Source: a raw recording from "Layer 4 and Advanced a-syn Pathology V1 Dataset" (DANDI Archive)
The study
Alpha-synuclein preformed fibrils, which seed Lewy-like aggregates, were injected into mouse primary visual cortex (V1), and neuronal calcium was imaged there in vivo. The collection follows layer 4 activity at 3-6 months and, in Thy1-jRGECO1a mice, activity at an advanced stage, 11-13 months after injection.

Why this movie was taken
It is one of many runs, not chosen for its content. It shows live Thy1-jRGECO1a mouse 1127, V1, 12 months after injection; the file does not say whether fibrils or control. The run is labelled DG, read as drifting gratings; stimulus times are not stored. Two-photon imaging of jRGECO1a, a red calcium indicator in excitatory neurons, brighter when they fire; it does not label aggregates. Left: fluorescence, fixed contrast. Right: same field, dF/F against each pixel's 30th percentile in this clip, 0% (black) to +44% (white); fine speckle is noise, embossed edges are motion. Raw rate 10 Hz, 4 frames averaged, so 0.4 s per frame; 150 frames, 0-59.6 s, raw frames 176-775 of 1500. Rigidly aligned (largest shift 1 px), smoothed in time and space, so brief events are blurred. Scale not recorded; orientation may be rotated or mirrored.

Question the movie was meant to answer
Which cells or structures in this field change in calcium signal during the visual stimulation run, when, where, and how synchronously?

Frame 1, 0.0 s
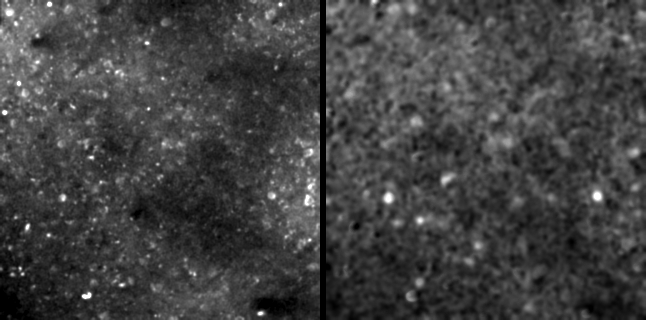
This field is a patch of living mouse V1 in which Thy1-driven jRGECO1a fills excitatory neurons. When one of these neurons spikes, calcium enters through voltage-gated channels and binds the sensor, so the cell body brightens quickly and dims over hundreds of milliseconds or longer as calcium is cleared. In V1, drifting gratings normally recruit small, orientation-selective subsets, fed by thalamic and recurrent excitation and held sparse by inhibition. The run asks which neurons respond, and how closely together, 12 months after an injection that may or may not have been fibrils. Aggregates are not labelled.

The clip opens mid-run with sparse activity already under way. Two well-separated, compact cell bodies carry by far the strongest calcium signal, and each matches a soma visible in the fluorescence. A handful of weaker spots, one irregular, could be dimmer or partly out-of-focus neurons, while most of the tissue stays near baseline. Slightly raised signal in the neuropil on one side may be pooled axonal and dendritic activity. Many of the brightest puncta hardly stand out in dF/F, so they are bright without being elevated now; they are possibly lipofuscin or sensor accumulated in lysosomes, both known in aged or jRGECO1a-expressing cortex. One frame cannot tell grating-driven from spontaneous firing.

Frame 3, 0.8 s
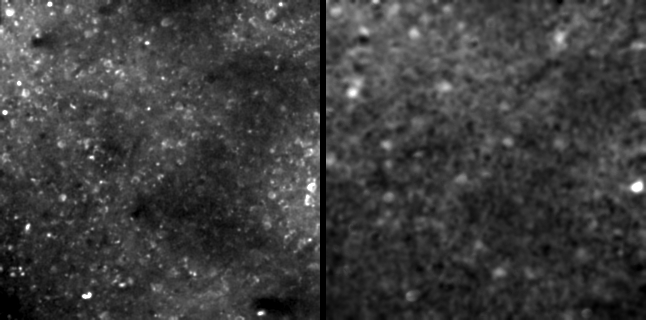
Activity passes from one small set of neurons to another. The two cells that led at the start have stopped firing or slowed sharply: both somata dim by 0.4 s, and by 0.8 s one is near baseline and the other only faint. That fall probably reflects calcium being pumped out and unbinding from jRGECO1a, although temporal smoothing makes the decay time only approximate.

Meanwhile a neuron at the field's edge, only weakly raised at first, climbs through 0.4 s to become the strongest signal, and its soma brightens in the fluorescence too, so this is probably a spike burst. A compact cell on the opposite side and a more diffuse spot also rise, mostly in the last step. The sets overlap in time but peak apart, which argues against a field-wide synchronous event. Different orientation preferences or spontaneous firing could both explain this.

One earlier weak spot persists as a crescent around a very bright, steady structure, so it is more likely motion than activity.

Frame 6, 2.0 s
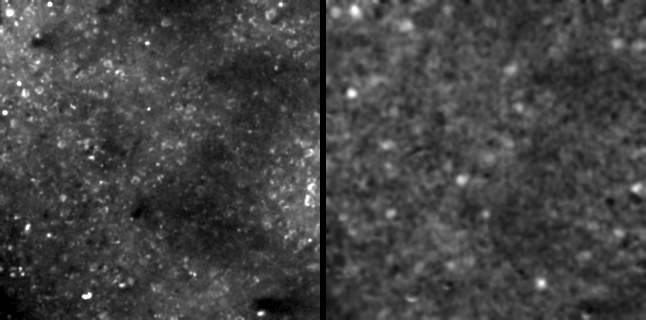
Firing keeps turning over among scattered neurons, each on its own time course. The edge neuron that led at 0.8 s stays strong through 1.2 s and then fades, as expected if its burst has ended and calcium is being cleared. The compact cell on the opposite side stays raised throughout, which suggests continued spiking rather than decay from one brief burst.

Other somata peak in turn: one at 1.2-1.6 s, and another, far from it, appears abruptly at 1.6 s and holds. By 2.0 s a cell near a corner is at its strongest and a mid-field cell is still climbing. Two close neighbours even diverge, one fading as the other rises. Such local mixing fits the salt-and-pepper tuning known in rodent V1, though independent spontaneous firing would look similar.

The neuropil also lifts modestly across previously dark tissue by 1.2 s. This may be shared synaptic input, but slight focus drift could contribute.

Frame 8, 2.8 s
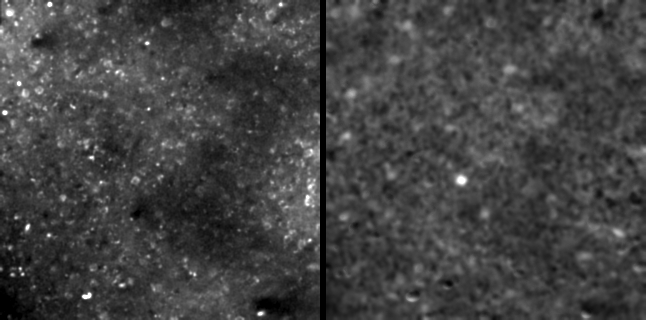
Activity narrows from many scattered neurons to one dominant cell. The mid-field neuron brightens further by 2.4 s and stays strong at 2.8 s. Its sustained rise suggests continued spiking, since one brief burst should already be fading.

The other leaders drop out one after another. One soma near the opposite margin loses about half its signal by 2.4 s and is nearly gone by 2.8 s, while the corner cell fades a little later and the persistently active compact cell later still. Grating responses of jRGECO1a in mouse V1 halve about 0.4 s after the stimulus ends [PMC4846379], so these falls are about as fast as the sensor can report. The differences therefore probably reflect mainly when each neuron stopped firing. The joint decline could mark weakening shared drive or a stimulus transition, but nothing here times the grating.

Near the side edge, a cell-sized signal strengthens at 2.4 s with a faint streak leading from it, possibly an active dendrite, though motion could also draw such a line. Neuropil dims in one lower patch while a small upper patch lifts weakly, which argues against a uniform network event.

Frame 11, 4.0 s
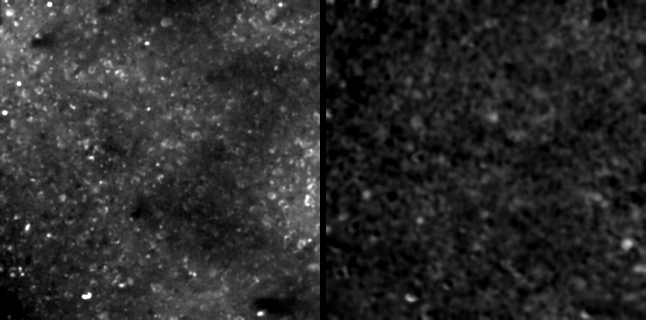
The mid-field neuron's burst ends and the lead passes on again, before calcium signal sinks across nearly the whole field. That soma drops sharply by 3.2 s and is faint by 3.6 s, consistent with spiking having stopped and calcium being cleared. Other cells were already rising: one farther up the field and a small compact one near the opposite margin from the streak both peak around 3.6 s, as does a side-margin neuron that was one of the two leaders at 0.0 s. Beside the earlier streak, a second cell-sized signal appears by 3.6 s and stays bright as the first fades, probably a neighbouring neuron.

By 4.0 s the neuropil has lost about 7% of its fluorescence since 3.2 s almost everywhere, and several somata dim with it. Brighter tissue loses more than neighbouring darker tissue, whereas added stray light would come off equally everywhere. The steady bright puncta keep their height above their surroundings, so laser power and focus did not simply drop. The likelier reading is a shared fall of calcium in the fine axons and dendrites of the neuropil, as synaptic drive weakens, perhaps at a grating transition or a change in arousal.

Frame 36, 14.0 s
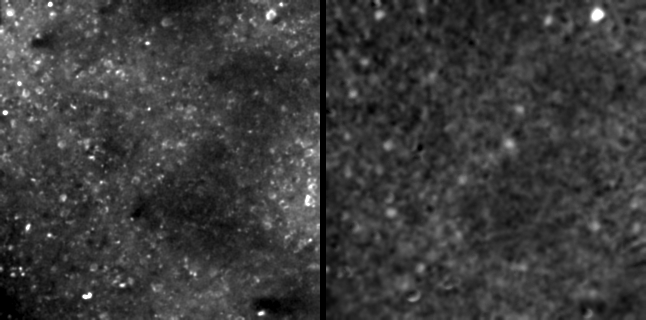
The neuropil settles into a cycle of about 4 s, and several neurons fire at their own recurring point within it. Shared signal reaches troughs at 4.4-4.8, 8.4 and 12.8 s, with each recovery passing through a plateau to a late peak, the tallest so far at 7.2 s and another at 11.2 s. Each trough lasts only about a second, so the fall at 4.0 s was not a lasting silencing. So regular a rhythm points to repeated stimulus periods driving pooled axonal and dendritic calcium. Gratings are known to drive mouse V1 neuropil more reliably than its somata [PMC5519560]. The latest fall reaches one upper corner last.

Somatic bursts are staggered across this cycle, but they recur. A neuron near an upper corner fires at 5.2-5.6 s, again near 9.2 s and most strongly at 13.2-14.0 s, each time about a second after a trough, and its soma is clearly brighter in raw fluorescence. The mid-field neuron fires later in the cycle, at 6.0 s and again at 10.0-10.4 s. The side-margin neuron peaks later still, at 11.2-11.6 s, just before the fall, and is nearly lost by 12.4 s. A lower cell stays visible through the last trough, so focus was not wholly lost there.

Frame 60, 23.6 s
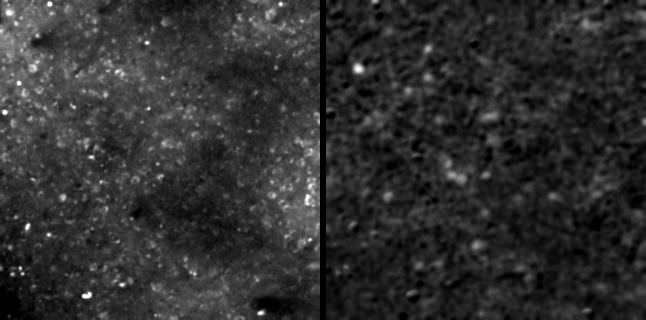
A neuron near the upper corner, which dominated at 14.0 s, fires strongly again at the same point in the shared cycle. Field-wide signal reaches troughs at 16.4 and 20.4 s, keeping the 4 s spacing. This soma is only weakly raised at 17.6 s, then surges at 21.2-22.0 s, fades by 22.4 s and is near baseline by 23.2 s. Its bursts now follow several troughs by about a second but differ in size from cycle to cycle. That suggests a stimulus-locked response graded by which grating is shown, or by trial-to-trial variability. The bright soma close by at 19.6 s is a separate neighbour that fires late in the cycle, so even adjacent cells keep different timing.

Just before the drop, a mid-field neuron led a scattered active set. At 20.0 s the same somata remain, only fainter, as neuropil around them loses about 10%. The steady bright puncta do not lose height with it, so a shared fall in neuropil calcium is likelier than dimmer illumination or lost focus.

Two touching upper cells near the opposite margin fire in sequence: one from 20.8 to 22.4 s, then its neighbour, which leads by 23.6 s. A small cluster of mid-field neighbours brightens together by then, perhaps through shared input.

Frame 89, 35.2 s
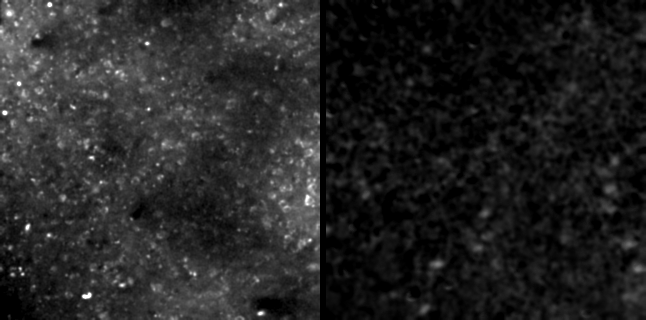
The 4 s cycle continues, and its recovery weakens after 32 s while some neurons keep firing on their own schedules. Troughs fall at 24.4, 28.8 and 32.8 s, the one at 28.8 s deepest, when a single lower soma that had peaked at 28.0 s still stands out. The upper-corner neuron fires again about a second after the first two, at 25.2-26.0 s and strongly at 29.6-30.4 s, but barely at 34.0 s. It therefore keeps its place in the cycle while its amplitude varies, as expected if successive gratings drive it unequally.

At 31.2-31.6 s neuropil is raised and a scattered set of somata is strongly active, led by a mid-field cell and several near one side margin. At 32.0 s the background drops first across the lower field, and by 32.8 s nearly all of it is below baseline. Somata still stand out in place, so focus was not fully lost, although edge artefacts at 31.6-32.0 s suggest slight brain movement.

During the trough, the edge neuron that led at 0.8 s rises through 33.6 s as its neighbours fade, and another near the top surges briefly, probably with spikes. By 35.2 s neuropil has recovered less than in earlier cycles, perhaps because this grating drives the field weakly, and modest activity favours lower and side-margin cells.

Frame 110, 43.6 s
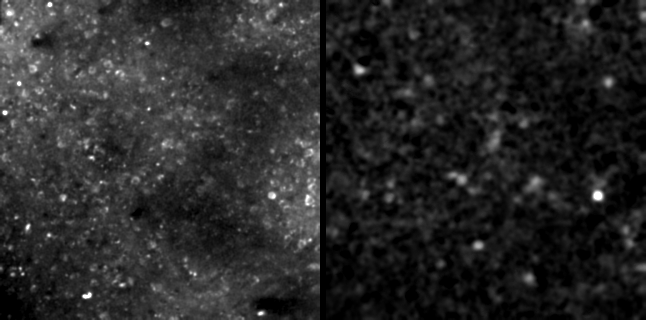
The shared signal falls twice more on its 4 s cycle, with troughs at 36.4 and 40.4 s, and different small sets of neurons fire before, during and after each recovery. Two neighbours near one corner and a lower cell lead at 37.2 s, early in the first of these cycles. At 39.6 s, late in it, another soma leads, with a beaded diagonal line beside it. The same soma and the same beads were active at 7.2-7.6 s, so the line is probably a dendrite or a fixed row of cells. At 40.0 s background falls to baseline or below nearly everywhere, while that soma and several others stay visible but dimmer.

As background recovers, the compact cell first seen at 0.8-2.0 s rises from 41.2 s, peaks at 42.0-42.4 s and is gone by 43.2 s. It is not the neuron near the opposite upper corner, which stays weak in these cycles. The compact cell has now peaked about 2 s after a multiple of 4 s in many cycles.

By 43.2 s neuropil lifts and the active set changes. A neighbour of the compact cell appears, and the side-margin neuron, undetectable at 42.4 s, dominates through 43.6 s, its soma bright in raw fluorescence, probably from a spike burst. Both tend to fire late in the cycle, so the switch repeats an order set by the stimulus rather than a chance handover.

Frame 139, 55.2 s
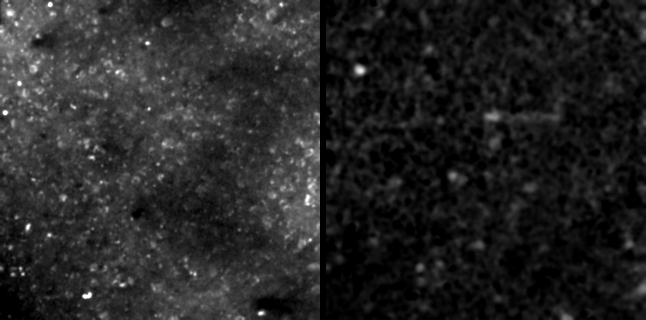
Cells near one upper corner repeat a firing order seen earlier, while the shared signal keeps its 4 s cycle. Troughs come at 44.4, 48.4 and 52.4 s, and a shallow dip of about 3% at 54.0-54.4 s falls inside a cycle rather than breaking it. Active somata stay visible in place at 52.0 s, and steady puncta keep their height above the dimming neuropil, which favours a real fall in neuropil calcium over changing light or focus.

Mid-field and compact upper cells lead at 49.2-50.0 s, and other mid-field cells follow at 51.2-51.6 s. After the drop, a lower cell peaks at 53.2 s. A neuron near the top then surges at 54.4 s, and the compact cell rises with it. As both fade, the compact cell's neighbour leads by 55.2 s. The compact cell and this neighbour also fired in that order at 42.0 and 43.6 s, and more weakly at 22.4 and 23.6 s, always about 1.2-1.6 s apart. That repeat supports stimulus locking. The neuron that surged at 54.4 s is a third cell.

The side-margin neuron that dominated at 43.6 s is quiet by 55.2 s, its soma dim again, consistent with calcium clearance. The straight streak runs from a cell-sized spot and bends at its far end, and the spot with a fainter trail lit up in the same place in earlier cycles, so it is more likely an active neurite than a scan artefact.

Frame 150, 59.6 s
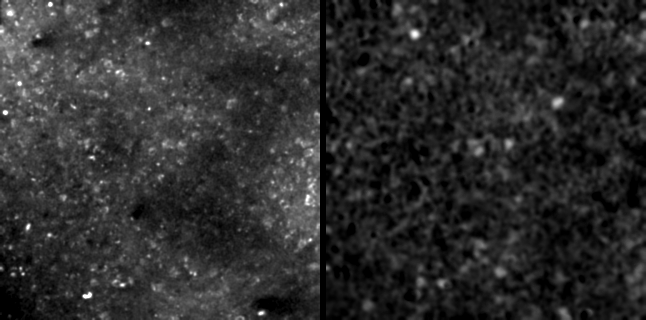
The shared signal falls once more on schedule, as deeply as in other recent troughs, then returns with a new set of active neurons. Background is already almost gone at 56.0 s, 4 s after the previous drop, and is lowest at 56.4 s. The neuron that led at 55.2 s still stands out weakly at 56.0 s and is gone by 56.8 s, probably through calcium clearance added to the common loss. Puncta stay sharp and keep their height above their surroundings, so the loss is probably calcium leaving the neuropil as shared drive lapses, rather than dimmer light or lost focus.

At 57.6 s a neuron near the opposite upper corner and one toward the side margin emerge first. The corner cell is the one that dominated at 14.0 and 22.0 s, again a little over a second after a trough, though weaker. Both fade by 58.8 s as background recovers. By 59.6 s two widely separated neurons dominate and two mid-field cells rise with them, probably from fresh spiking. One of the two also led at 39.6 s, late in that cycle as now. Dark cell-sized patches hint at slight tissue movement.

Somatic firing stays sparse and staggered, but the stagger is not random: each of these neurons tends to return at its own point in the 4 s cycle.

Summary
In V1, drifting gratings excite sparse sets of excitatory neurons whose spikes admit calcium, brightening jRGECO1a until the calcium is cleared. Here the whole field follows a 4.0 s cycle. Shared signal falls by about 7-17% near every multiple of 4 s, bottoms out within about a second, recovers to a plateau and peaks again just before the next fall. The fall is larger where tissue is brighter, and steady puncta do not share it. It is therefore mostly calcium in the fine processes of the neuropil, not stray screen light, laser power or focus.

Somata ride on the same cycle. Two groups stand out: one, including the upper-corner neuron (13.6, 21.6 and 30.0 s), the compact upper cell (42.0 and 50.0 s) and the mid-field neuron (2.4 and 10.0 s), peaks about 1.5-2.5 s after each multiple of 4 s. The other, including the side-margin neuron (0.0, 11.6, 31.6 and 43.6 s), peaks at about 3.5-4 s, close to the neuropil peak. Each cell fires in only some cycles, often weakly or not at all in the rest. Overall brightness drifts down by roughly a tenth, possibly from bleaching, adaptation or focus drift.

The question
Largely answered for when and how synchronously. Scattered cell bodies change most, for about one to three seconds at a time. Of the 80 most variable spots, after removing local background, 58 carry a clear 4 s rhythm, against none or one at comparison periods. Their average timing in odd cycles predicts even cycles (median correlation 0.84). The neuropil changes nearly synchronously across the field, while somata fire in small overlapping sets, staggered within the cycle. Another grating run in this mouse and a grating run in another mouse also show a 4 s somatic rhythm, but a spontaneous run in this mouse does not. Locking to the stimulus is therefore well supported although stimulus times are not stored. Which part of the cycle is grating or blank screen, and each cell's orientation tuning, remain unknown. Without treatment identity nothing can be attributed to alpha-synuclein.

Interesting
1. Early and late somatic groups. They may be responses to the start and end of each grating, or to two stimuli within the 4 s period. Confidence: high for the two timings, low for the cause. Test: align the full run to stimulus times and vary grating and blank duration separately.

2. Neighbours with fixed order. The compact upper cell and its neighbour fire 1.2-1.6 s apart in at least three cycles, and the upper-corner neuron has an adjacent late-firing neighbour. Local mixing of response types within one stimulus period could explain this. The mid-field neuron's bursts are weaker after about 16 s, perhaps through adaptation. Confidence: high for the order, low for adaptation. Test: trial-averaged traces over the whole run, with neuropil and bleaching correction.

3. Steady bright puncta. They hold constant while neuropil and somata fluctuate, as expected of non-responsive jRGECO1a in lysosomes, described in V1 [PMC4846379] and in Thy1-jRGECO1a lines [PMC6181368]; lipofuscin is possible at this age. Confidence: high that they are not activity, moderate on identity. Test: spectral imaging, LAMP1 and phospho-synuclein staining, and uninjected age-matched controls.

